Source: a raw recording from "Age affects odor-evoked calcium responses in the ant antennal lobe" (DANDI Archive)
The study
The authors image odour-evoked calcium signals in the antennal lobe of living clonal raider ants (Ooceraea biroi), about two weeks or two months old (nurse-like or forager-like), to ask whether odour coding differs with age. Ants received five general odorants and two alarm pheromones, at 3% or 48% in paraffin oil, or the oil alone.

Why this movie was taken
It is one of many trials, not selected for what it shows. An 18-day-old worker (young group; clonal line B, ie1-DsRed, ObirOrco-QF2, 15xQUAS-GCaMP6s) is given 48% 4-methyl-3-heptanone, an alarm pheromone, triggered from 2.4 to 7.4 s (nominal lag 3 s; arrival at the antenna is not recorded). GCaMP6s reports calcium in Orco-positive sensory axons in the glomeruli. Two-photon, right lobe; up lateral, right anterior, though the view may be rotated or mirrored. Top: mean of 4 planes, 25-70 µm deep; bottom: 85-130 µm. Left: fluorescence, contrast set per row. Right: dF/F against the first 3 volumes (dark grey none, brighter rise, black fall). 40 volumes, 1.21 s apart, 0-47.18 s; 0.385 µm per pixel. Only 8 of 33 planes are used, so glomeruli can be missed. Depth motion and bleaching are uncorrected and can mimic change.

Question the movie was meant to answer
Does calcium in the glomeruli change around the odour stimulus and, if so, where, when and for how long?

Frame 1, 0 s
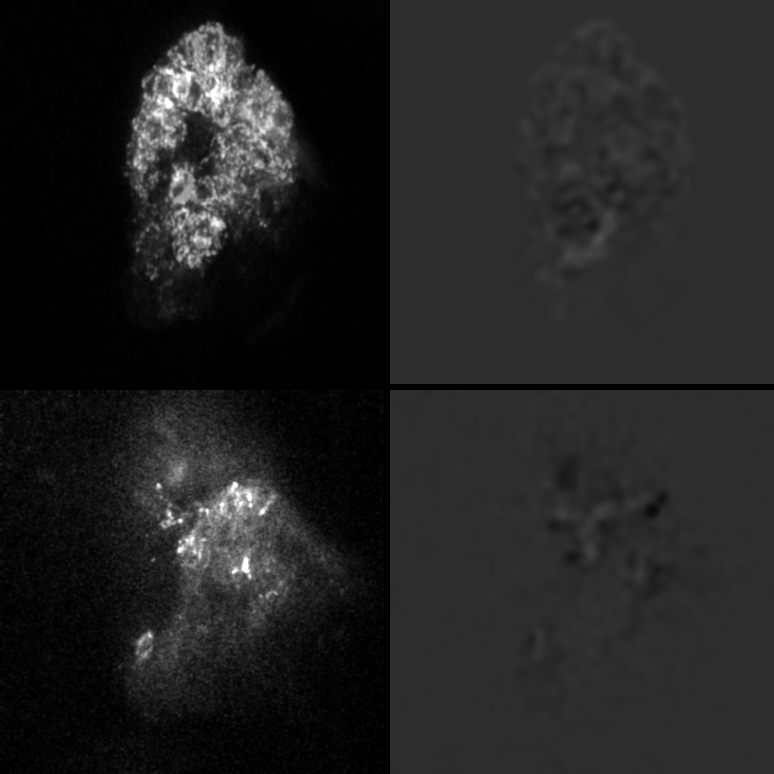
The antennal lobe is the ant's first olfactory relay. Receptor neurons in the antenna, each typically expressing one odorant receptor plus the co-receptor Orco, send axons here, and axons sharing a receptor generally converge on one of about 500 glomeruli. An odorant opens Orco-containing channels, the neurons spike, and calcium enters their terminals, where it drives transmitter release onto projection and local neurons. GCaMP6s sits only in the Orco-positive axons, so it reports this sensory input rather than the lobe's output. The test is whether concentrated 4-methyl-3-heptanone, an alarm pheromone, recruits many glomeruli or a few; earlier work in this ant found sparse responses to alarm pheromones.

No odour has been triggered yet, and the axons are at rest. In the shallower planes their resting fluorescence outlines tightly packed glomeruli around an unlabelled core, probably tracts and processes of other neurons. Deeper, a few bright clusters and one small ring-like glomerulus stand out from haze, where scattering may hide others. The dF/F is nearly flat, as it must be in a volume that helps define its own baseline; the faint paired light and dark edges around glomeruli suggest slight tissue movement, not calcium signals.

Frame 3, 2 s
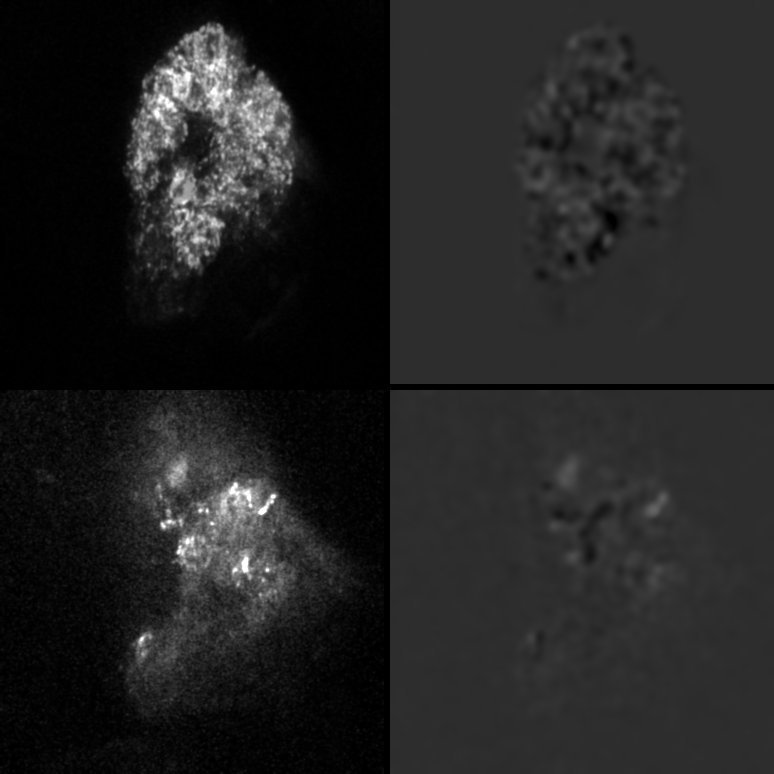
The receptor axons still show no odour response. The trigger is only now starting, and with the nominal 3 s lag the pheromone should reach the antenna around 5.4 s. What changed is most likely the brain's position: the living tissue seems to have shifted in depth, so the fixed planes now cut different axon terminals. In the shallower planes the crisp glomerular outlines soften, with small rises and falls interspersed across the whole lobe. Deeper, a short rod of labelled axons and a diffuse lateral patch brighten while neighbouring processes fade, and the small ring-like glomerulus loses part of its rim.

Calcium entry would brighten a whole glomerulus without redrawing its shape. Spontaneous firing could contribute to the diffuse patch, but its coincidence with these other changes favours movement. Gut or antennal muscles probably move the brain this way. Because this volume also belongs to the baseline, the shift blurs the reference, and later edge-shaped signals deserve caution.

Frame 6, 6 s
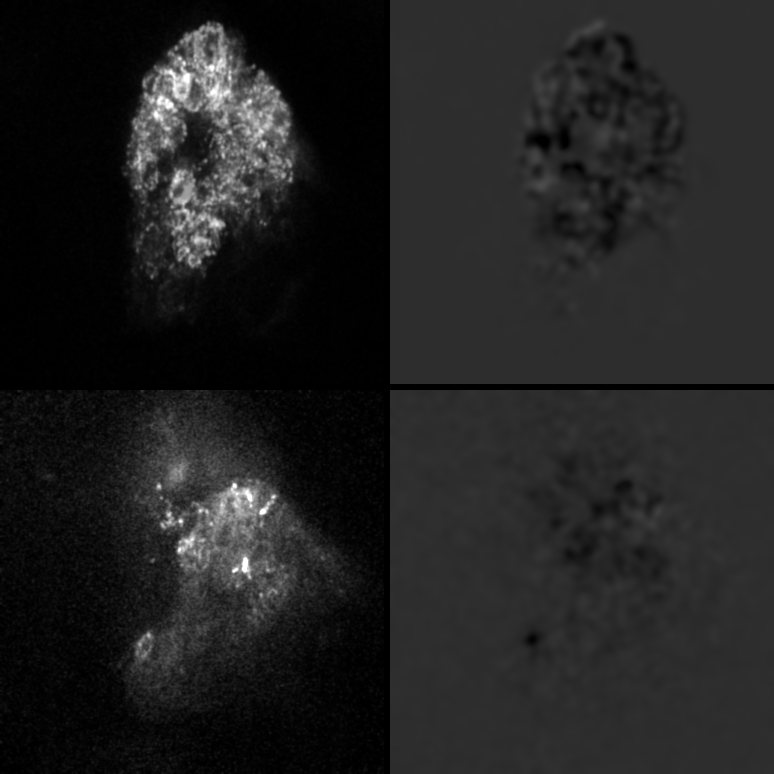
The receptor axons show no clear response to the pheromone yet. On the nominal schedule 4-methyl-3-heptanone reached the antenna only about half a second ago, so the neurons may have barely begun to fire, and GCaMP6s needs a few hundred milliseconds to brighten. Actual arrival could also be later.

The brain instead seems to have moved again. The labelled rod and the diffuse lateral patch stayed raised through 5 s, then lost their excess together by 6 s, while the small ring-like glomerulus regained its rim and the shallow glomerular outlines sharpened. Loss of both signals at once supports movement over spontaneous firing as the cause of the patch.

Fluorescence is now slightly lower across much of the lobe, with dark spots in the shallow planes and at the ring-like glomerulus. Odour-driven inhibition of terminals could lower calcium, but these patchy falls accompany redrawn anatomy, so displacement, perhaps with some bleaching, is likelier.

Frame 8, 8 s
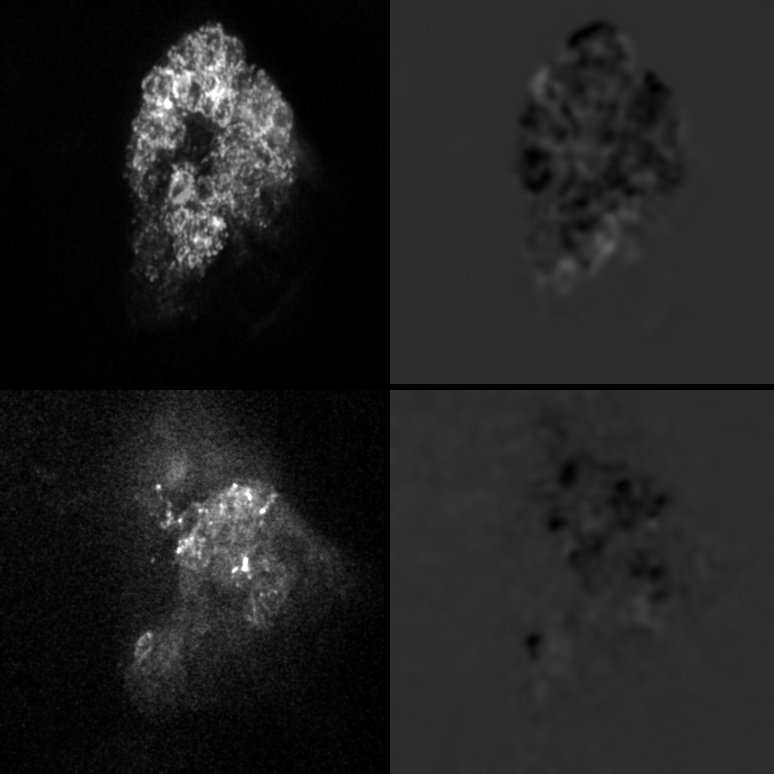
A small group of receptor axons may now be responding to the pheromone, at the posterolateral shoulder of the shallow lobe. On the nominal schedule the odour has been at the antenna for about 3 s, so calcium should be entering any responsive terminals. This patch, about the size of one or two glomeruli, climbs from about 5% above baseline at 6 s to 18% at 8 s while most of the lobe dims. A local rise against a general fall, at the expected time, is the best candidate so far, although its glomerular outline also changes slightly and the brain is moving again.

Movement explains the rest better. A strip at the medial end of the shallow lobe also brightens at 7-8 s, but it follows the lobe's edge, while the lateral tip and the posterior and anterior margins darken as if the tissue had shifted or tilted. In the deeper axons a curved anteromedial outline begins to appear at 8 s, while scattered processes and the small ring-like glomerulus stay below baseline. No glomerulus brightens strongly as a whole, so broad, strong recruitment is absent in these planes so far.

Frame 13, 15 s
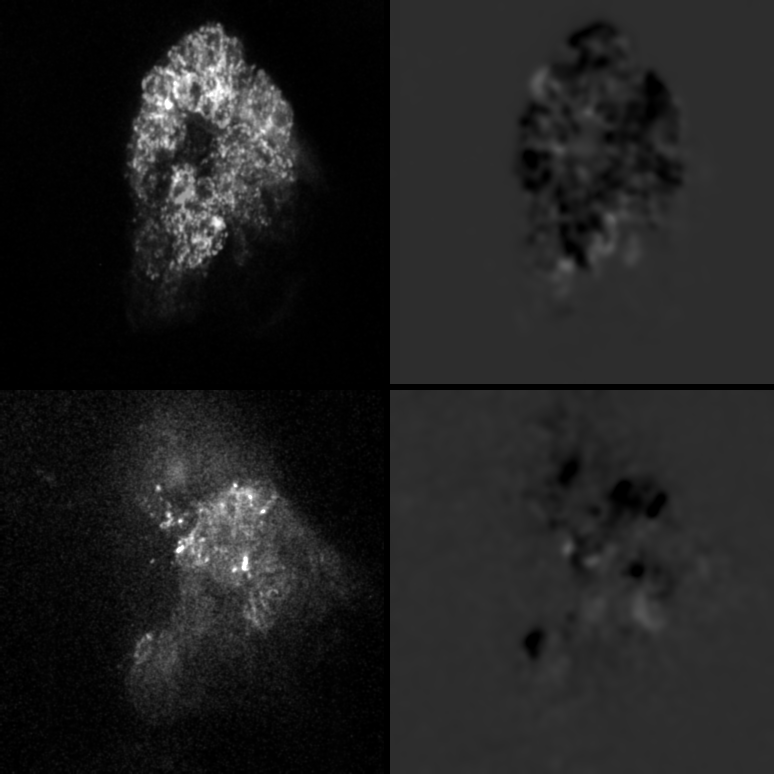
Terminals at the posterior edge of the deep main cluster now brighten sharply, the likeliest odour response so far. They were near baseline at 8 s, jump to about 35% above it by 10 s, within nominal odour exposure, hold that level to 13 s and fall to about 20% by 15 s. The puncta already present become brighter and fuller while neighbouring axons dim, as expected if calcium fills responsive terminals. In another trial of this odour in the same ant the same spot brightened far more, above 100%, and for longer. The spot also rose before odour arrival in an ethanol trial, so spontaneous firing or movement could contribute here.

The shoulder patch of the shallow lobe peaks at 10-12 s, about 23% above baseline, and then stays near 20%. It repeats in the other pheromone trial but not with ethanol, which supports an odour-linked change. Much of the surrounding movement pattern repeats too, so displacement at the lobe's edge is not excluded.

A deep anteromedial glomerulus shows a weaker rise at 11-15 s with redrawn outlines, so response and drift are mixed there. Losses across the shallow lobe ease and deepen between volumes, with the medial strip strongest at 12 and 15 s, probably because muscles tilt the tissue.

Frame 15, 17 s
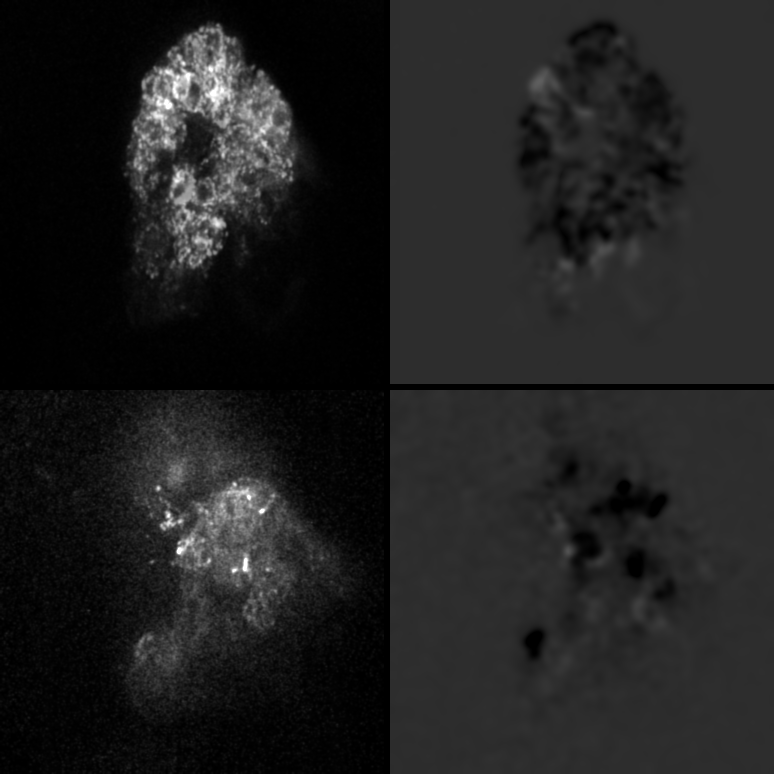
The candidate responses now follow different time courses while another shift redraws the lobe. The deep terminals at the posterior edge of the main cluster decline further, to about 15% above baseline at 17 s. A gradual fall after the nominal odour end fits calcium clearing and GCaMP6s unbinding, although axons leaving the planes could add to it. The deep anteromedial glomerulus returns almost to baseline by 17 s, but neighbouring puncta darken and the ring-like glomerulus loses its crisp rim, so drift is at least as likely there.

The posterolateral shoulder patch holds near 20% and spreads slightly at 17 s without brightening further. Persistence 6 to 7 s past the nominal odour end could mean firing that outlasts the stimulus: in Drosophila, some receptor axons give prolonged calcium responses that outlast the odour (PMC5960692). Lasting displacement at the lobe's edge would look similar.

Elsewhere movement dominates. After holding through 16 s, the shallow losses ease along the anterolateral margin and spread through the medial interior, and the medial strip loses its excess within one volume. Such a swap fits a tilt or depth change better than calcium clearing.

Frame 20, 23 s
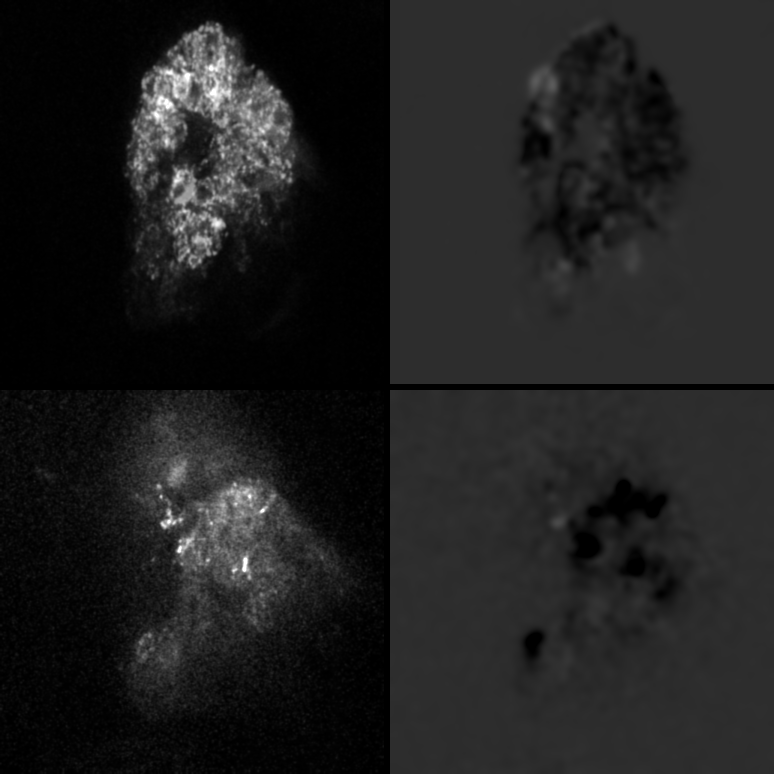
The deep axon response appears to be over, about 13 s after the nominal odour end. The terminals at the posterior edge of the main cluster were still about 15% above baseline at 18 s, reached it by 19 s and are slightly below it at 23 s. Their excess therefore lasted roughly 8 to 9 s, plausible for a short odour pulse read out by a slow indicator. Losses among the lateral axon clusters deepen and merge, and the glomerulus beside the responsive terminals darkens, so displacement and bleaching probably shortened the visible decay.

The posterolateral shoulder patch persists near 20% and extends slightly medially along the posterior edge, beside a darkened area. Lingering odour or prolonged firing could hold calcium up this long, but so could tissue that has stayed displaced; the steady level does not separate them.

The rest of the shallow lobe shows movement: losses in the medial interior deepen at 18 s and ease by 22-23 s while the anterior side becomes more uniformly dark. The deep anteromedial glomerulus stays near baseline. A diffuse posterolateral patch recovers from below baseline as its outline sharpens, probably because its axons re-enter the imaged planes.

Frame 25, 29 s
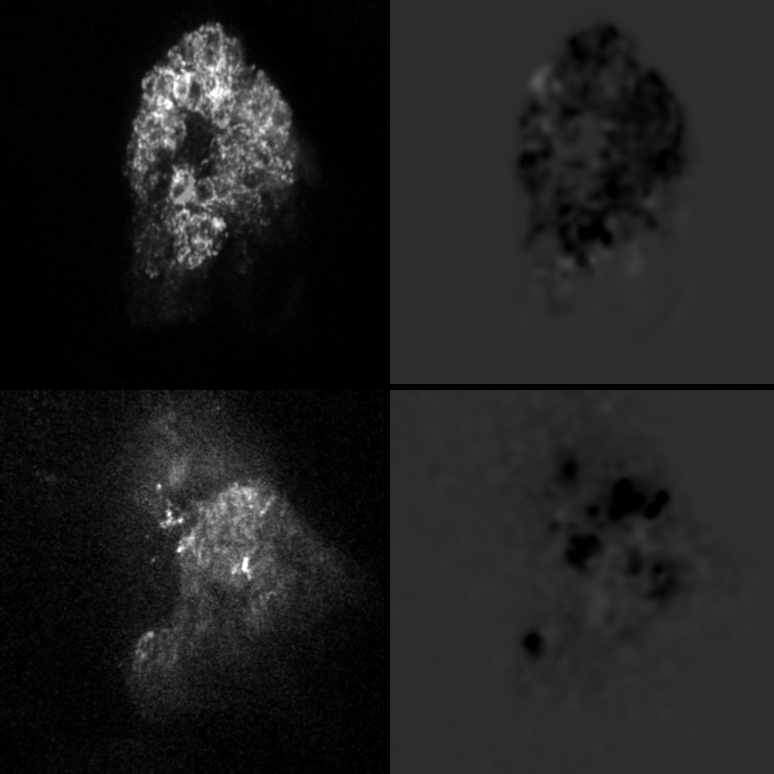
The receptor axons show no new calcium rise nearly 20 s after the nominal odour end. The posterolateral shoulder patch loses its medial extension, but its core stays near 20% above baseline while the lobe around it continues to dim. Prolonged firing or lingering odour could hold these terminals up, yet so flat a signal also suits tissue that has settled in a displaced position. The deep terminals at the posterior edge of the main cluster remain below baseline, so no excess of theirs remains visible.

Movement still explains the other changes. In the shallow lobe, losses at the medial end deepened at 24 s, eased at 25 s and returned by 28-29 s. Such rapid reversals are too quick to be bleaching and probably reflect muscle-driven tilting.

Deeper, the diffuse posterolateral patch that had recovered by 23 s fades again, while the loss beside a bright rod in the medial part of the main cluster, distinct from the lateral rod seen earlier, eases. These opposite changes fit different axons entering and leaving the planes. The ring-like glomerulus stays dim overall, although part of its rim sharpens from 28 s.

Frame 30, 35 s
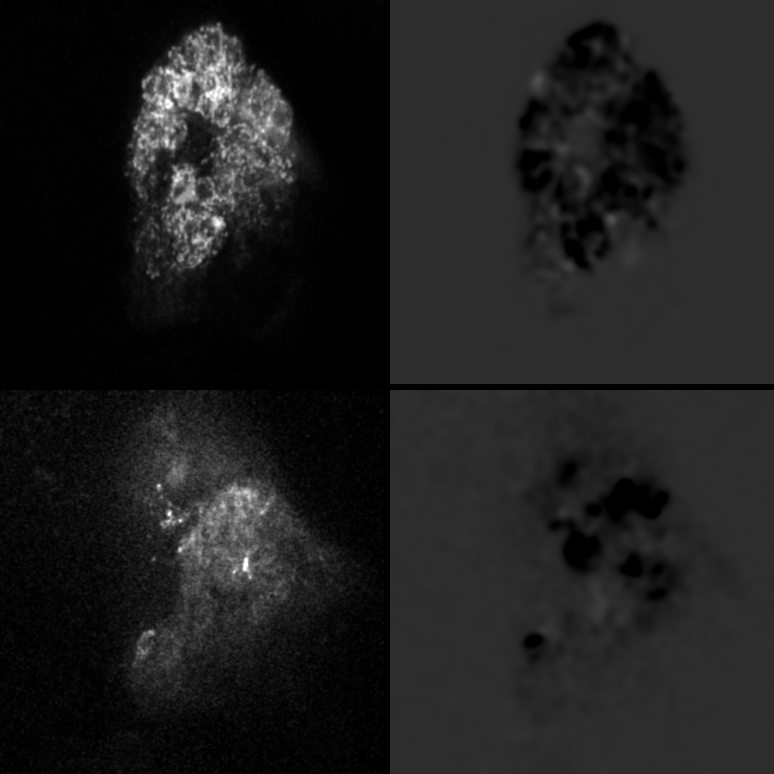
The receptor axons show no new calcium rise about 25 s after the nominal odour end, and brain movement still sets the pattern. In the shallow lobe, losses at the medial end deepened from 30 to 33 s and eased at 34 s. Within the next volume they returned and spread to the lateral tip and the anterior and posterior margins. Bleaching is too gradual for such a jump, and inhibition of so many inputs at once, this late, is unlikely. One glomerulus medial to the unlabelled core gains a faint rim at 35 s, but its outline is redrawn rather than filled, so it probably moved relative to the planes.

The shoulder patch narrows and weakens from about 20% to 12% above baseline by 34-35 s. Relative to the dimming lobe it has fallen much less, so bleaching may account for part of the decline; slow calcium clearance or a tilt could account for the rest.

Deeper, losses grow on the posterior side of the main cluster, taking in the terminals that had brightened during the odour, and return beside the bright medial rod. The ring-like glomerulus keeps part of its outline as its deficit shrinks, so bleaching alone cannot explain its earlier dimming; its axons probably left the planes and partly returned.

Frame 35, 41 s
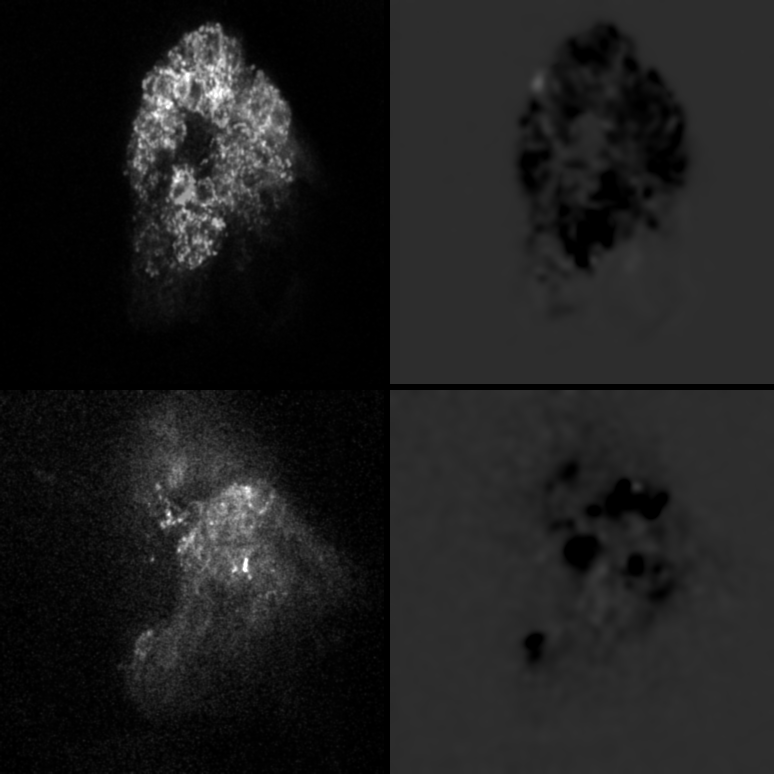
The receptor axons show no new calcium response about 31 s after the nominal odour end, and the brain is still moving through the imaged planes. The widespread losses of 35 s eased by 36 s at the lateral tip and along the anterior margin, and the faint rim beside the unlabelled core vanished with them, which supports displacement over firing in that glomerulus. Losses in the medial interior then deepened through 39 s, eased at 40 s and returned at 41 s. Reversals within one volume fit muscle-driven tilting better than bleaching or sustained inhibition, although bleaching may contribute to the overall deficit.

The shoulder patch rebounded at 36 s to about 18% above baseline as nearby losses eased, then settled near 14%. Movement therefore modulates this signal, but the rebound alone does not reveal whether the persistent part is calcium or displacement. Deeper, the ring-like glomerulus loses its outline again and the terminals that had brightened during the odour stay dark, while edges within the main cluster sharpen and a punctum appears among its lateral axons, probably as different axons enter the planes.

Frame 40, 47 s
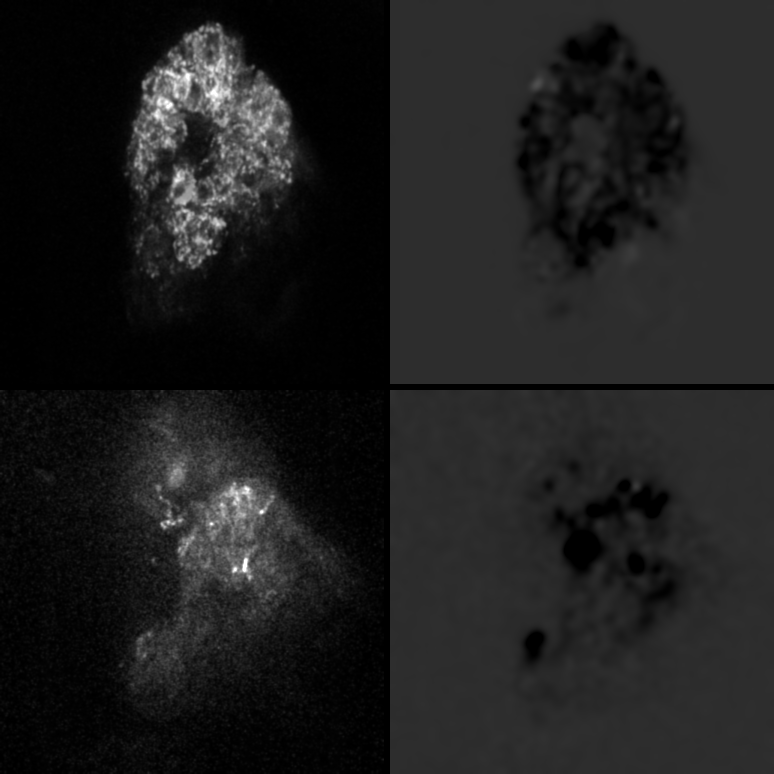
The receptor axons end the trial with no new response, about 37 s after the nominal odour end. In the shallow lobe, losses in the medial interior eased from 42 to 46 s, then partly returned at 47 s as the lateral tip darkened. Beside the unlabelled core, the new losses trace curved glomerular borders rather than filling glomeruli, as expected when labelled rims slide past fixed planes. The shoulder patch declines from about 17% to 8% above baseline, either from slow calcium clearance or as its axons leave the planes.

Deeper, the posterolateral patch sharpens and regains signal at 47 s while a short process appears at the anterior side of the main cluster, probably as both enter the planes. The strongest losses persist, perhaps from lasting displacement plus bleaching.

Overall, 4-methyl-3-heptanone recruited few glomeruli in these planes. Terminals at the posterior edge of the deep cluster gave the most response-like transient, from about 10 to 18 s, and the posterolateral shoulder gave a smaller but longer rise from 7-8 s. Both are probable rather than certain, because the brain moved throughout. That is compatible with sparse coding, although other responses could be hidden or lie in unsampled planes.

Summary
Receptor neurons in the antenna carry odour information into the antennal lobe, where axons sharing a receptor generally converge on one glomerulus. Spiking admits calcium into their terminals, so GCaMP6s in these Orco-positive axons reports sensory input to the lobe, not its output. At 0 s the axons were at rest, outlining packed glomeruli around an unlabelled core. By 2 s, before the pheromone should have arrived, the brain had apparently shifted, and different axons entered and left the imaged planes. During nominal exposure (about 5.4 to 10.4 s), a posterolateral shoulder patch of the shallow lobe rose from about 5% at 6 s to 23% at 10 s, while most of the lobe fell. Terminals at the posterior edge of the deep main cluster jumped to about 35% at 10 s, held to 13 s and returned to baseline by 19 s. The shoulder stayed near 20% to about 30 s and declined to 8% by 47 s. A medial strip also rose at 7-8 s but fluctuated with losses elsewhere. Most other changes reflect movement, probably muscular, with some bleaching.

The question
Yes, probably, at a few sites and not across the lobe. The best candidate is the deep posterior site: it rises within nominal exposure, lasts roughly 8 to 9 s, and the same spot brightened by more than 100% in another trial of this odour in the same ant. Moderate confidence is right, because that spot also rose by about 35-40% before odour arrival in an ethanol trial. The second candidate is the shoulder, with onset at 7-8 s and a plateau from 10 to about 30 s. It repeats in the other pheromone trial and not with ethanol, but much of the movement pattern repeats as well, so lasting displacement remains possible. A weaker deep anteromedial rise at about 8-15 s is mixed with drift. Few responsive sites fit sparse coding but do not prove it, because movement could hide small signals and most planes are not shown.

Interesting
First, the two candidates differ in duration: the deep terminals lose their excess within about 9 s, while the shoulder stays up for more than 30 s. Prolonged receptor-axon responses occur in Drosophila (PMC5960692), so receptors may differ in how long they fire, but displacement could sustain the shoulder signal (low confidence in a true difference). Motion-corrected full volumes, repeated trials and paraffin oil controls would separate these.

Second, the deep glomerulus beside the responsive terminals, on the posterior side of the main cluster, is crisply outlined at 0 s, partly visible at 17 s and nearly lost by 35-47 s. The loss is clear, its cause is not: axons may have left the planes, bleached or been inhibited. It also means the visible decay of the neighbouring response may be cut short. Neighbouring planes and a calcium-independent axonal label would distinguish these.

Third, resting signal differs between glomeruli: some show bright rims with dim centres, while one just medial to the unlabelled core looks more filled. I am fairly sure of the difference. It could reflect axon arrangement, reporter expression, resting calcium or simply where the planes cut. Anti-GFP staining with a synaptic marker, compared with live resting signal in the same glomeruli, would test this.

